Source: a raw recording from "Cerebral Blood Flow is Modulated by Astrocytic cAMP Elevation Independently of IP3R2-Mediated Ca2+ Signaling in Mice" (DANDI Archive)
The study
The authors ask whether raising cAMP in mouse cortical astrocytes, which wrap the brain's blood vessels, changes vessel diameter, and whether this needs calcium release through the IP3 receptor type 2. The bacterial enzyme bPAC, which makes cAMP under blue light, was expressed in astrocytes by AAV.

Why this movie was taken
It is one of many recordings, with different light-pulse lengths and with control mice for comparison; it was not chosen for what it shows and may be uneventful. A male C57BL/6j bPAC mouse, about 10 weeks old, under ketamine-xylazine anaesthesia, is filmed from above over somatosensory cortex with a one-photon macroscope. A red astrocyte calcium indicator (560 nm excitation) brightens as calcium rises; vessels are dark and single cells are not resolved. Left: fluorescence at fixed contrast. Right: smoothed brightness change from the first 14 s (mid-grey none, white brighter, black dimmer; range ±47.7%). Blue light is on from 14.2 to 14.4 s; an even flash then is light leaking into the camera. The clip is an excerpt, 0 to 89.4 s, 150 frames about 0.6 s apart, each averaging three raw frames. Motion and bleaching are uncorrected; blood volume, movement and bleaching also alter brightness. Scale not recorded.

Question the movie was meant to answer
Does astrocyte calcium signal change after a 200 ms blue-light pulse in a bPAC mouse, and if so when, where and in which direction?

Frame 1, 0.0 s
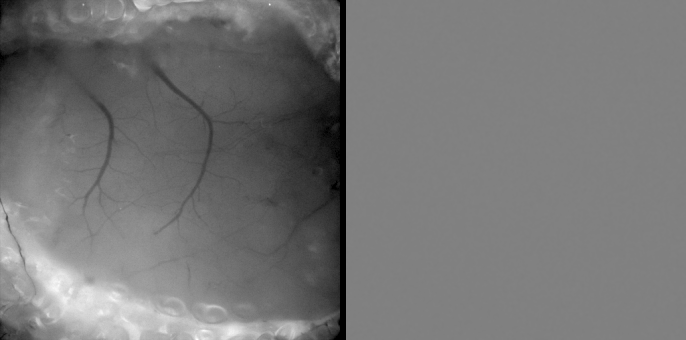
Astrocytes in the somatosensory cortex are at rest here, seen through the cranial window as a diffuse glow in which the calcium signals of many cells blur together. Their fine processes contact synapses and their endfeet sheathe the vessels, so one cell touches both neurons and blood supply. Pial vessels cross the surface, two large trunks tapering into fine branches; they look dark because blood absorbs light and carries no indicator. I cannot tell arteries from veins by shape alone. The bright rim is probably bone, cement and window edge, not responding cortex.

Astrocytes are known to release calcium from the endoplasmic reticulum largely through IP3 receptor type 2, usually when noradrenaline or other transmitters act on Gq-coupled receptors. Ketamine-xylazine tends to quieten this activity. The coming blue pulse bypasses those receptors: bPAC will convert ATP to cAMP inside the astrocytes, and the question is whether that alone raises calcium. It could, for instance if protein kinase A sensitises IP3 receptors, but that is a hypothesis here.

The change map is even mid-grey across cortex and vessels, so calcium lies close to its baseline mean, with no local event. This frame belongs to that baseline, and one frame cannot exclude slow spontaneous activity.

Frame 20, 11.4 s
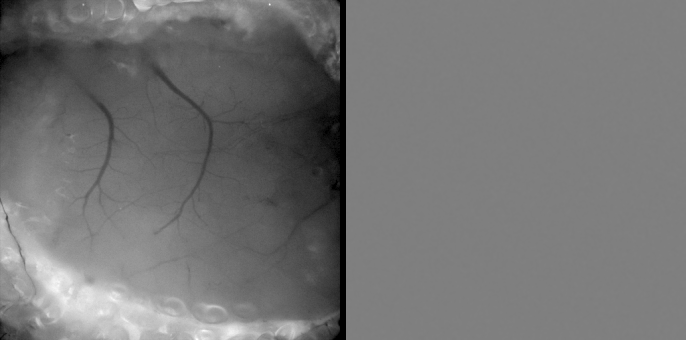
The astrocytes stay quiet through these 11 s of baseline: the change map remains even mid-grey over cortex and vessels, with no wave crossing the tissue and no patch brightening in step. Any spontaneous calcium transients are too small, or too scattered among cells, to survive blurring. Anaesthesia probably contributes by damping the noradrenergic drive behind large synchronous astrocyte events in awake mice.

The pial trunks and branches keep their course and calibre, so no change in vessel tone is disturbing the signal. bPAC absorbs blue light through its flavin and should respond little to 560 nm, and nothing here hints that the imaging light is driving a calcium rise, though cAMP itself is not measured. The one trend is a loss of under 1% that cortex and rim share, which looks more like bleaching or lamp drift than falling calcium. It is far too small to hide a sizeable response, but carried on for a minute or more it could imitate a slight drop in calcium.

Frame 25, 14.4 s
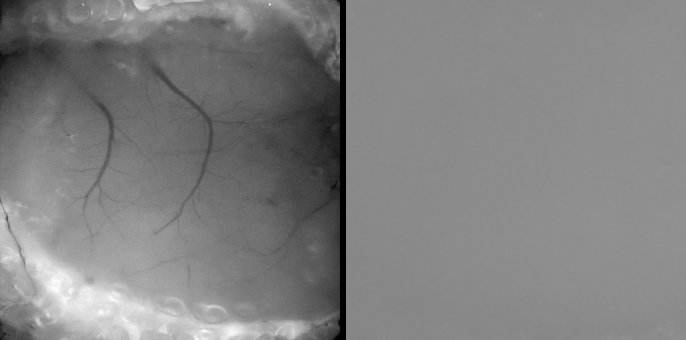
The blue pulse has just been delivered, so bPAC in the astrocytes should now be starting to make cAMP, but no calcium response can be read yet. The astrocytes stay at baseline through 13.8 s. At 14.4 s the whole field brightens by a few percent in a single step, across cortex, dark vessels and even the bright rim outside the tissue. Astrocytes cannot explain a rise that includes bone and cement and has no front or focus, so this is the expected leak of blue light into the camera, which could hide a small early calcium change.

In other work, blue light switches bPAC's flavin domain on quickly, and the enzyme stays active for seconds after the light ends, so cAMP should keep rising after this brief pulse. Any calcium release downstream would probably lag further. The pial vessels show no obvious calibre change. A real response should outlast the flash.

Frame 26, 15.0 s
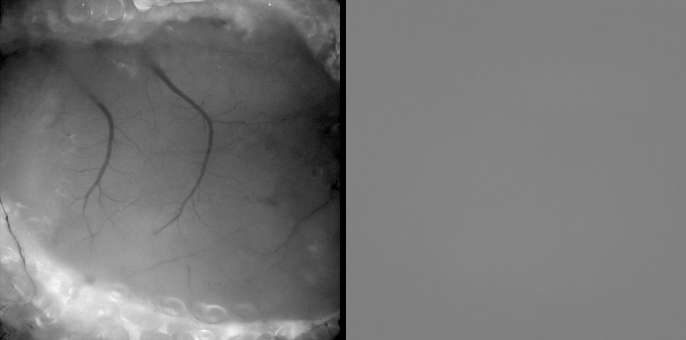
The astrocytes may already be starting to respond about 0.6 s after the pulse. The flash has gone and the rim is back within a fraction of a percent of where it was, but the central cortex sits about 2 points above its level just before the light, with smaller gains around it. Bone and cement cannot respond, and light leak would not spare them, so the leftover signal belongs to tissue.

Its size calls for care. In two control mice without the bPAC response, a longer 3 s pulse also left about 1 point in the cortex for a fraction of a second, and some red calcium indicators brighten briefly under blue light without any calcium (PMC4846379). A small early calcium rise plus such an after-effect is therefore the best reading. bPAC is probably still making cAMP, which the indicator does not report, so any early release would be happening while cAMP is still building. The pial trunks and branches keep their calibre, with no early dilation or constriction.

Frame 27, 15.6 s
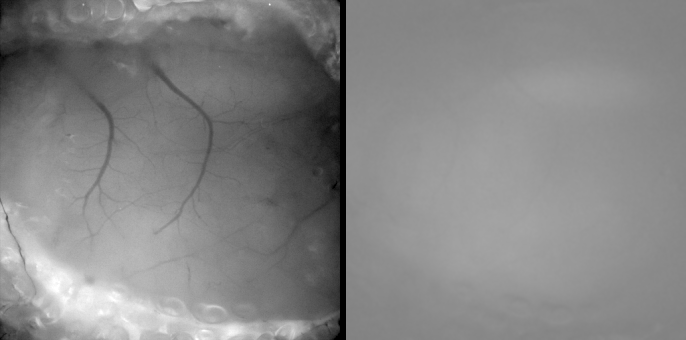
The astrocytes are now unmistakably raising calcium, about 1.2 s after the blue pulse ended. The indicator jumps to roughly 12% above baseline between the trunks and 8-10% elsewhere in the cortex. A band beside the thick end of the second trunk stands out from the tissue around it but stays below the centre. The rim reaches only 3-4% and the trunks appear as faintly dimmer lines. A tissue-shaped rise after the flash has ended argues against another light leak, and control mice given longer blue light show nothing like it. A fall in blood volume could also brighten the cortex, but the vessels show no calibre change.

No spreading front is visible, so many astrocytes probably respond in parallel to their own bPAC-made cAMP, although 0.6 s sampling could miss a fast wave. A second between light and calcium leaves time for a few biochemical steps, but this frame cannot identify them or test IP3 receptor type 2. The uneven strength might reflect differences in bPAC or indicator expression, or in illumination.

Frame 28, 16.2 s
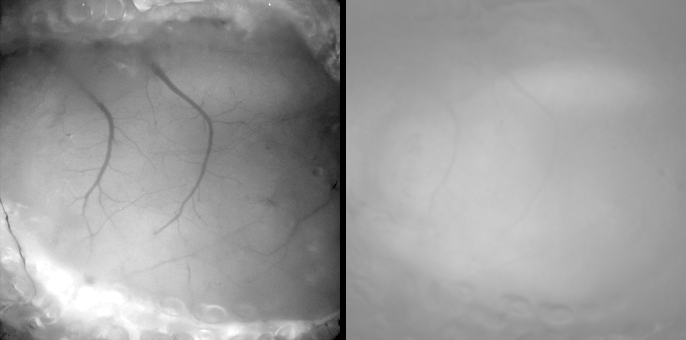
The astrocytes are raising calcium steeply across the cortex: the indicator climbs from about 10% to roughly 25% above baseline in 0.6 s. The second step is at least as large as the first, so release is still outpacing clearance into stores and out of the cells. The same broad territory brightens further, including the band beside the thick end of one trunk, with no visible front crossing the tissue. This fits many astrocytes responding nearly in step to their own cAMP, perhaps amplified by calcium-induced release from the endoplasmic reticulum, though the frames identify no channel.

Both trunks now stand out as lines of smaller fractional change, probably because blood holds no indicator and masks the astrocytes beneath. Their calibre looks unchanged, so dilation or constriction is unlikely to explain so large and widespread a rise. The outer rim brightens less, probably through light scattered from responding cortex.

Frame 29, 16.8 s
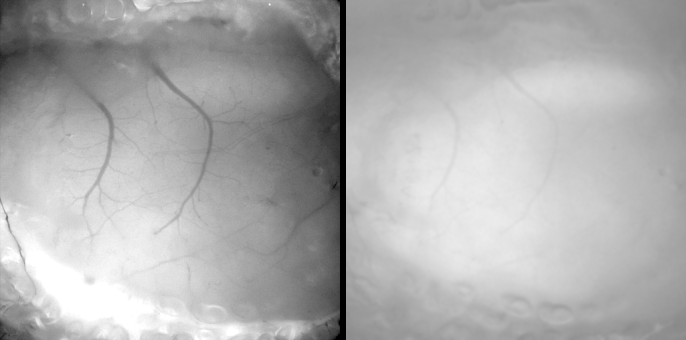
The astrocytes keep driving calcium up, though a little less steeply: the indicator goes from about 26% to 38% above baseline in the most responsive cortex, a gain of 11-12 points against 14 in the interval before. Release still outruns pumping back into stores, with no plateau yet. Cortex around and between the two trunks gains most and has stayed ahead since the rise became clear; the band beside the second trunk follows at about 32%. The tissue brightens in place without an advancing edge, which supports cells responding in parallel more than a wave passed between neighbours. Cortex farther to the side and near the first trunk's thick end lags, perhaps through weaker expression or less blue light.

A gain sustained for almost 2 s, when the light is long off, suggests that cAMP already made, or still being made by bPAC, keeps the release pathway engaged. Whether this is IP3 receptor type 2 cannot be told here. The trunks keep their calibre, so any vascular response has yet to become visible; their weaker change says nothing about whether endfeet are responding.

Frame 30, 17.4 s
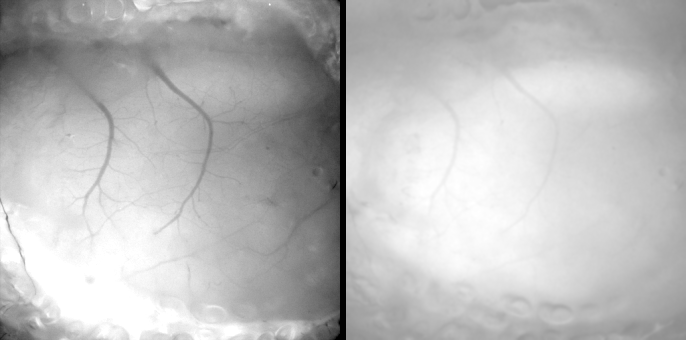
The astrocytes are still raising calcium about 3 s after the pulse, but the climb is easing. The indicator reaches roughly 44% above baseline between the trunks, a gain of 6-7 points against 11-14 in each of the previous two intervals. Cortex beyond the second trunk slows too, from about 8 points to 5, although it has reached only 32%. That is well inside the display range, so the slowing is not a clipping effect. Stores emptying, pumps working harder as calcium rises, or IP3 receptors being inhibited by high calcium would all fit, and the frames cannot separate them. Indicator saturation is a weaker explanation, since less responsive cortex slows at the same moment.

Cortex toward the side also gains, so the response is deepening over the same broad territory rather than travelling away from a source. Finer pial branches now show as weaker lines, as expected where blood masks a stronger astrocyte signal. Both trunks keep their calibre, so calcium has risen well before any visible change in vessel tone.

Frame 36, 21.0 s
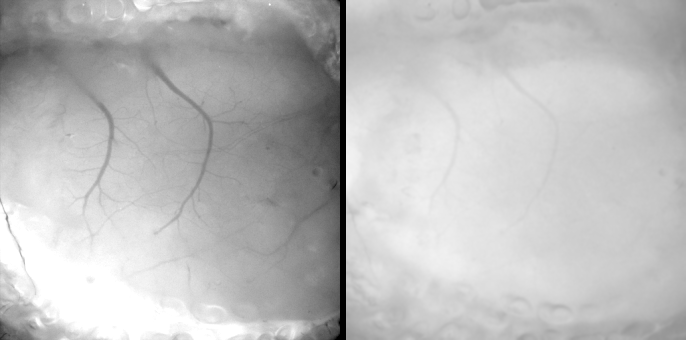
The astrocytes pass their calcium peak and begin to recover. The indicator tops out near 46% above baseline between the trunks, and close to 50% around the first trunk, about 4 s after the pulse. It then falls steadily to about 34% between the trunks and 28% beyond the second one. The peak is ordered in space: the centre turns over at about 18.3 s, the outer side of the first trunk near 18.9 s and the margin around 19.5 s. A graded dose of blue light or bPAC could make the edge slower, as could a slow outward spread; there is no sharp front to settle it.

Clearance now outpaces release, probably through SERCA pumps refilling the endoplasmic reticulum and export across the plasma membrane, while release weakens. Release seems to fail before the enzyme does, since bPAC's activity takes about 10 s to fade after light in other cells (PMC8522238). Cortex on the outer side of the first trunk now stays brightest, as its later peak would predict.

The trunks keep their calibre. More blood in unresolved small vessels could add to the dimming, so not all of it need be calcium clearance.

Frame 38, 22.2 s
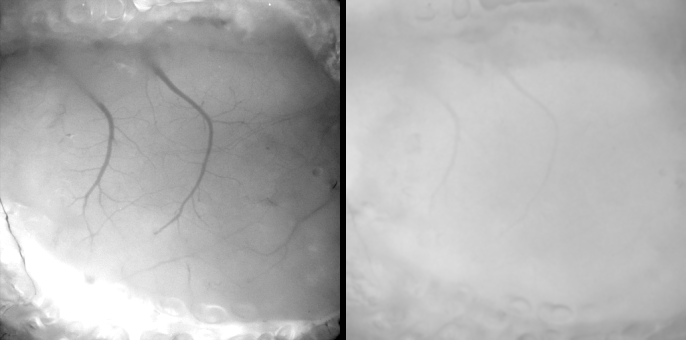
The astrocytes keep clearing calcium, with no second rise to suggest renewed release. The indicator falls from about 34% to 26% above baseline between the trunks over 1.2 s, and to slightly lower levels beyond the second trunk. That is roughly 4 points per frame, against 10-15 during the climb, so removal is several times slower than release was. If bPAC is still making cAMP, it is no longer enough to hold calcium at its peak, perhaps because stores are partly depleted or release channels have become less active.

The whole territory declines together, without a retreating edge. Cortex on the outer side of the first trunk and near the thick end of the second stays somewhat brighter, which fits later or slower recovery there. The trunks fade in the change map, as expected when the astrocyte signal around them shrinks, and they show no obvious calibre change. Smaller changes, or blood filling unresolved capillaries, remain possible.

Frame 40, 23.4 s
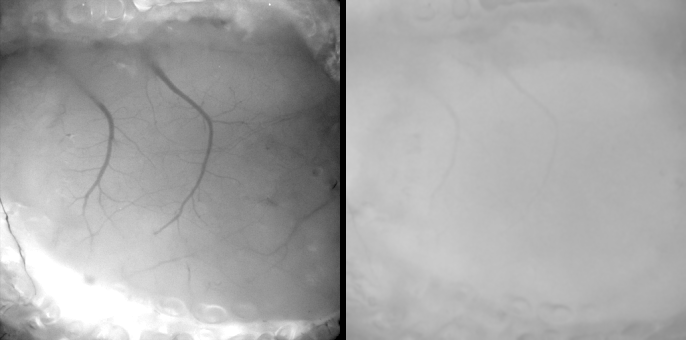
The astrocytes go on lowering their calcium, and the cortex that rose earliest now sits among the lowest. Between the trunks the indicator falls from about 26% to roughly 20% above baseline in 1.2 s, and to slightly less beyond the second trunk. The loss is about 3 points per frame, perhaps slightly less than before, as expected if pumps slow when there is less calcium to remove, though the difference is small.

Cortex on the outer side of the first trunk and near the thick end of the second stays a little higher, so the regional lag persists. The central tissue is now barely brighter than the margin, although it led during the climb. Faster clearance there could explain this, but so could blood filling small vessels and absorbing more light. The pial trunks show no obvious calibre change that would support the second reading, and unresolved capillaries leave it open.

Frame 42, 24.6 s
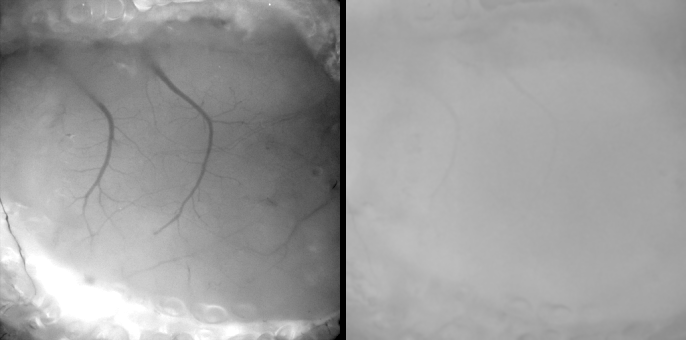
The astrocytes continue to clear calcium about 10 s after the pulse, and the decline is easing. Between the trunks the indicator drops from about 20% to roughly 15-16% above baseline in 1.2 s, near 2 points per frame against 3-4 earlier. This supports the idea of pumps slowing as less calcium remains to be removed, although a low level of continuing release would give the same curve.

Cortex on the outer side of the first trunk, the late-recovering region, still sits a few points higher but is now dimming at least as fast as the centre. That suggests its astrocytes are following the same course with a delay, rather than holding calcium up through prolonged release. The second trunk has nearly vanished from the change map, as the tissue signal around it shrinks. Neither trunk changes calibre visibly, so recovery proceeds without an obvious pial response, and added blood in capillaries remains untested.

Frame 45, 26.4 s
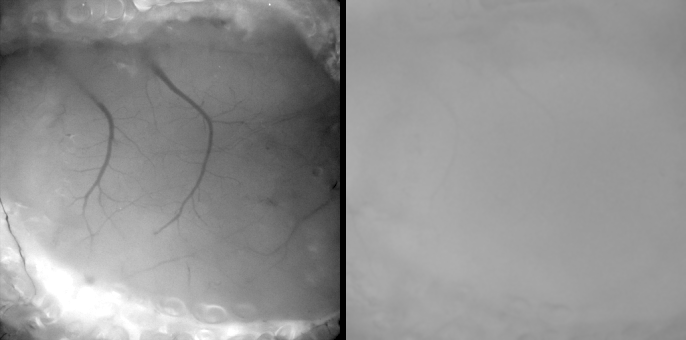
The astrocytes are nearing baseline calcium about 12 s after the pulse, and the decline is still easing. Between the trunks the indicator falls from roughly 16% to 12% above baseline over 1.8 s, about 1.4 points per frame, with no sign of renewed release. The outer side of the first trunk drops slightly faster, from about 20% to 15%, so the regional gap is narrowing. This again fits a delayed version of the same recovery rather than release that stays switched on there.

Cortex beyond the second trunk is among the lowest, near 10%, which needs no special cause: it also rose least, and it has kept about the same fraction of its peak as the cortex between the trunks, roughly a quarter. The margin has kept more of its own small peak, so it may cover slowly recovering tissue. The trunks keep their calibre as their traces fade from the change map, so a pial response is still not visible.

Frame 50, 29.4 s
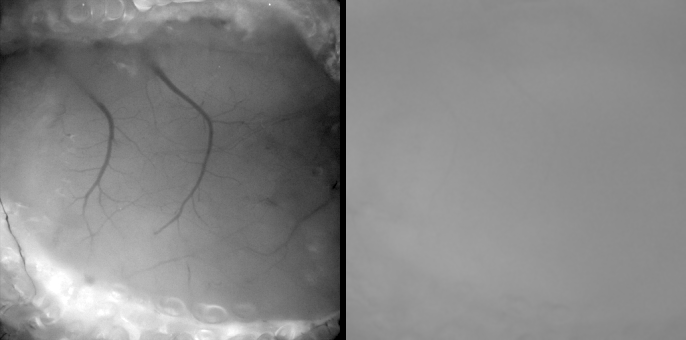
The astrocytes have cleared most of the calcium released after the pulse. About 15 s after the light, the indicator between the trunks eases from roughly 12% to 8% above baseline over 3 s. That is about 0.8 points per frame, close to half the previous rate, so the recovery now has a slow tail. Pumps working on a shrinking load would produce this, and so would weak continuing release from lingering cAMP; the curve cannot separate them.

Cortex on the outer side of the first trunk, at about 10%, is now less than 2 points higher and falling slightly faster, so the regional lag is closing and holds no separate plateau. Cortex beyond the second trunk remains among the lowest at about 5%. Slow dimming like that of the baseline would have taken only a point or so, so nearly all of this fall still reads as the transient ending. Both trunks have nearly merged into the change map while keeping their calibre, which leaves no visible pial dilation or constriction accompanying the recovery.

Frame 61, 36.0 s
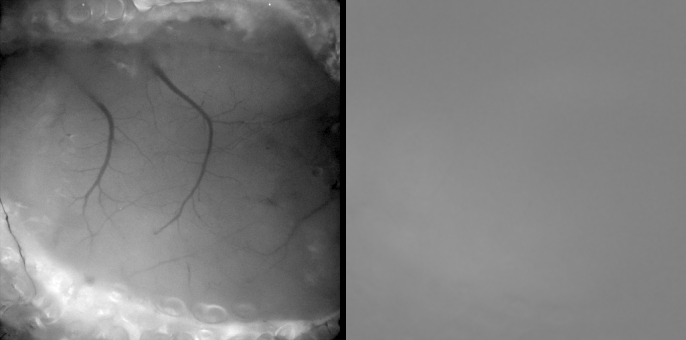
The astrocytes are approaching resting calcium about 22 s after the pulse, and the slow tail has flattened further. Between the trunks the indicator eases from about 8% to 5% above baseline over 6.6 s, roughly a third of a point per frame. No second rise interrupts it, so one brief pulse has produced a single calcium transient rather than repeated release, at least at this pooled scale. Either bPAC-made cAMP has largely been broken down, probably by phosphodiesterases, or it persists without driving much more release; the indicator cannot tell these apart.

The outer side of the first trunk is now only about 1 point higher than the cortex between the trunks, and the tissue near the trunks' thin ends is the last to recover, at about 7%. Cortex beyond the second trunk is within 2% of baseline. Slow dimming, which had cost control mice about 1.5% by this time, is hastening the apparent return slightly. The trunks keep their calibre, so no delayed pial response has appeared.

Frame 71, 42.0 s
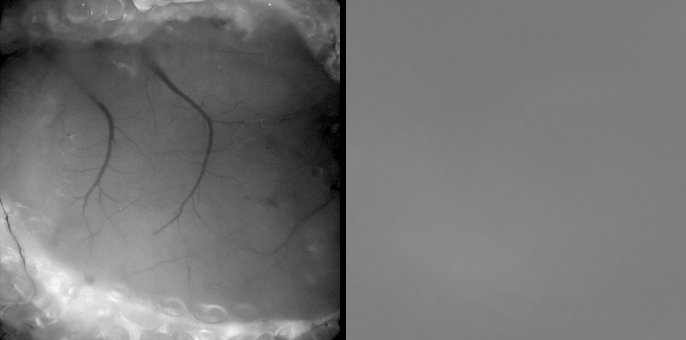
The astrocytes have almost returned to resting calcium by about 28 s after the pulse, and the late-recovering region has caught up. On the outer side of the first trunk the indicator falls by 4-5 points over 6 s, to about 1% above baseline, level with the cortex between the trunks. The tissue near the trunks' thin ends is last, still about 3% up. The decline is gradual with no rebound, so the regional lag looks like delayed recovery of one transient rather than release that stays on.

Cortex beyond the second trunk is at baseline, while the tissue near the trunks' thick ends and one side of the margin are already 1-2% below it. Control mice have dimmed by about as much by this time without any calcium rise, so this is no evidence of an undershoot; allowing for it, the central astrocytes may still hold calcium slightly raised. The pial trunks keep their calibre, so no late dilation or constriction has appeared.

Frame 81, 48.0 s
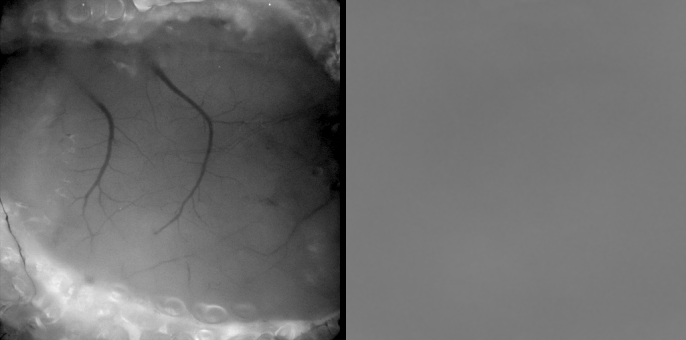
The astrocytes have probably just about finished their calcium transient by 34 s after the pulse. The last raised signal, near the thin ends of both trunks, falls by almost 4 points to just below baseline, and the outer side of the first trunk drops by as much to about 3% below. The regional difference has nearly closed, as expected if slower cortex was completing the same recovery.

Cortex between and beyond the trunks now sits 2-3% below baseline, and so does the margin. The shift is shallow and diffuse, without a focus or front. Control mice, which had no calcium rise, have dimmed by 2-2.5% by the same time, so bleaching or lamp drift is enough to explain this level and no calcium undershoot need be invoked. Depleted stores, still-active extrusion or more blood in unresolved vessels would show only as dimming beyond that drift. The pial trunks keep their calibre, giving no support for a large vascular contribution.

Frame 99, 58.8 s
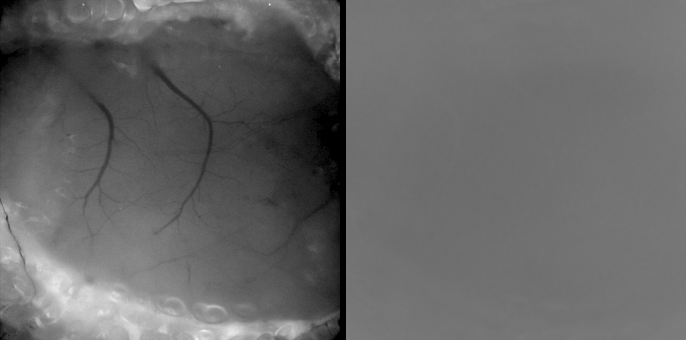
The astrocyte signal has sunk below its resting level instead of settling there, about 44 s after the pulse. The indicator declines gradually over these 11 s, to about 6-7% below baseline across the central cortex and around both trunks, and to about 4% at the margin. The outer side of the first trunk and cortex near the trunks' thin ends, which recovered late, have now joined the dip.

Slow dimming explains only part of it: two control mice without a calcium rise had lost 2-3% by this time, leaving an excess of 3-4 points here. The excess roughly matches the territory that responded, and the first trunk shows faintly as a line of smaller loss, so the change lies mainly in tissue. Astrocyte calcium may truly be below rest, for instance if stores are refilling or cAMP is holding release down. More blood in unresolved small vessels would also dim the cortex, and bleaching may simply be faster in this mouse. The trunks keep their calibre, so a pial change is not the explanation, and the dip has not begun to recover.

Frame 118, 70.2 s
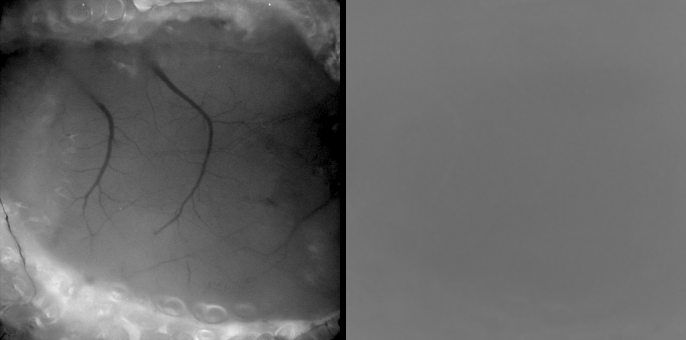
The astrocyte signal holds below its resting level about 56 s after the pulse, and the dip is no longer clearly deepening. The central cortex stays around 7% below baseline, after falling by several points between 48 and 59 s, and no new calcium rise breaks the plateau.

This levelling weakens steady bleaching as the sole cause. Control mice continue to dim slowly over the same seconds, so a flat trace here suggests that slow drift is being offset by a slight recovery underneath. A lasting low-calcium state remains possible, for example if stores are still refilling or cAMP is restraining release. A sustained increase in blood volume would look the same, because extra blood in unresolved vessels absorbs light.

The main trunks keep their calibre. The fine pial branches stay in place and lose a few percent of their contrast, much as the trunks do, as expected when the tissue behind them dims. Dilation would tend to darken them instead, so a visible pial response is unlikely, and the capillary explanation stays open.

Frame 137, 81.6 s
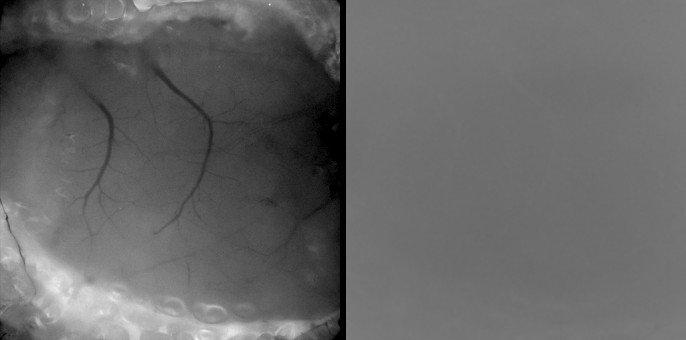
The astrocytes show no second calcium rise over these 11 s and barely change: about 67 s after the pulse the central cortex still sits 6-7% below baseline. The plateau has now lasted about 20 s, so whatever lowers the signal is much longer-lived than the peak of the calcium transient itself.

In control mice the slow dimming goes on through this interval, reaching 3.5-4.5%, so the excess here has shrunk to roughly 2-3 points. The level trace may therefore hide a slow return toward rest, cancelled by continuing drift. A new balance in the astrocytes, with less release or stronger extrusion, would hold calcium low in this way and could be fading. So would a rise in blood volume, if unresolved arterioles and capillaries stayed dilated after the transient. The main trunks keep their calibre and the fine pial branches look steady, so the frames cannot choose between these. A calcium-independent reference signal in the same mouse would help separate them.

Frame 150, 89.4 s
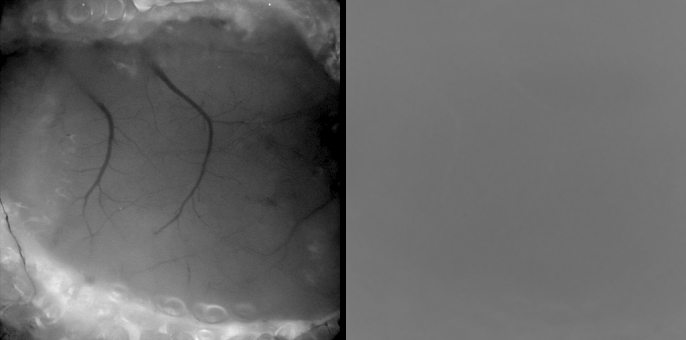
The astrocytes stay slightly below their resting signal about 75 s after the pulse, with no second calcium rise. The central cortex is about half a point closer to baseline than at 81.6 s, a small change but one that all regions share. Control mice are still dimming and have reached 4-5%, so only 1-2.5 points of the dip now exceed ordinary drift. Both a fading calcium undershoot and a fading increase in blood volume would recover like this. The main pial trunks keep their calibre, leaving both explanations open.

Over the whole movie, astrocyte calcium rises once after the 200 ms pulse: it may begin within 0.6 s of light off, is clear by 1.2 s, peaks near 4 s across most of the cortex and returns to about baseline in roughly 30 s, before the shallow dip. The broad, frontless onset fits parallel activation by bPAC-made cAMP. Two control mice given far longer blue light show no such rise, so light alone is an unlikely cause, while IP3 receptor type 2 remains untested here.

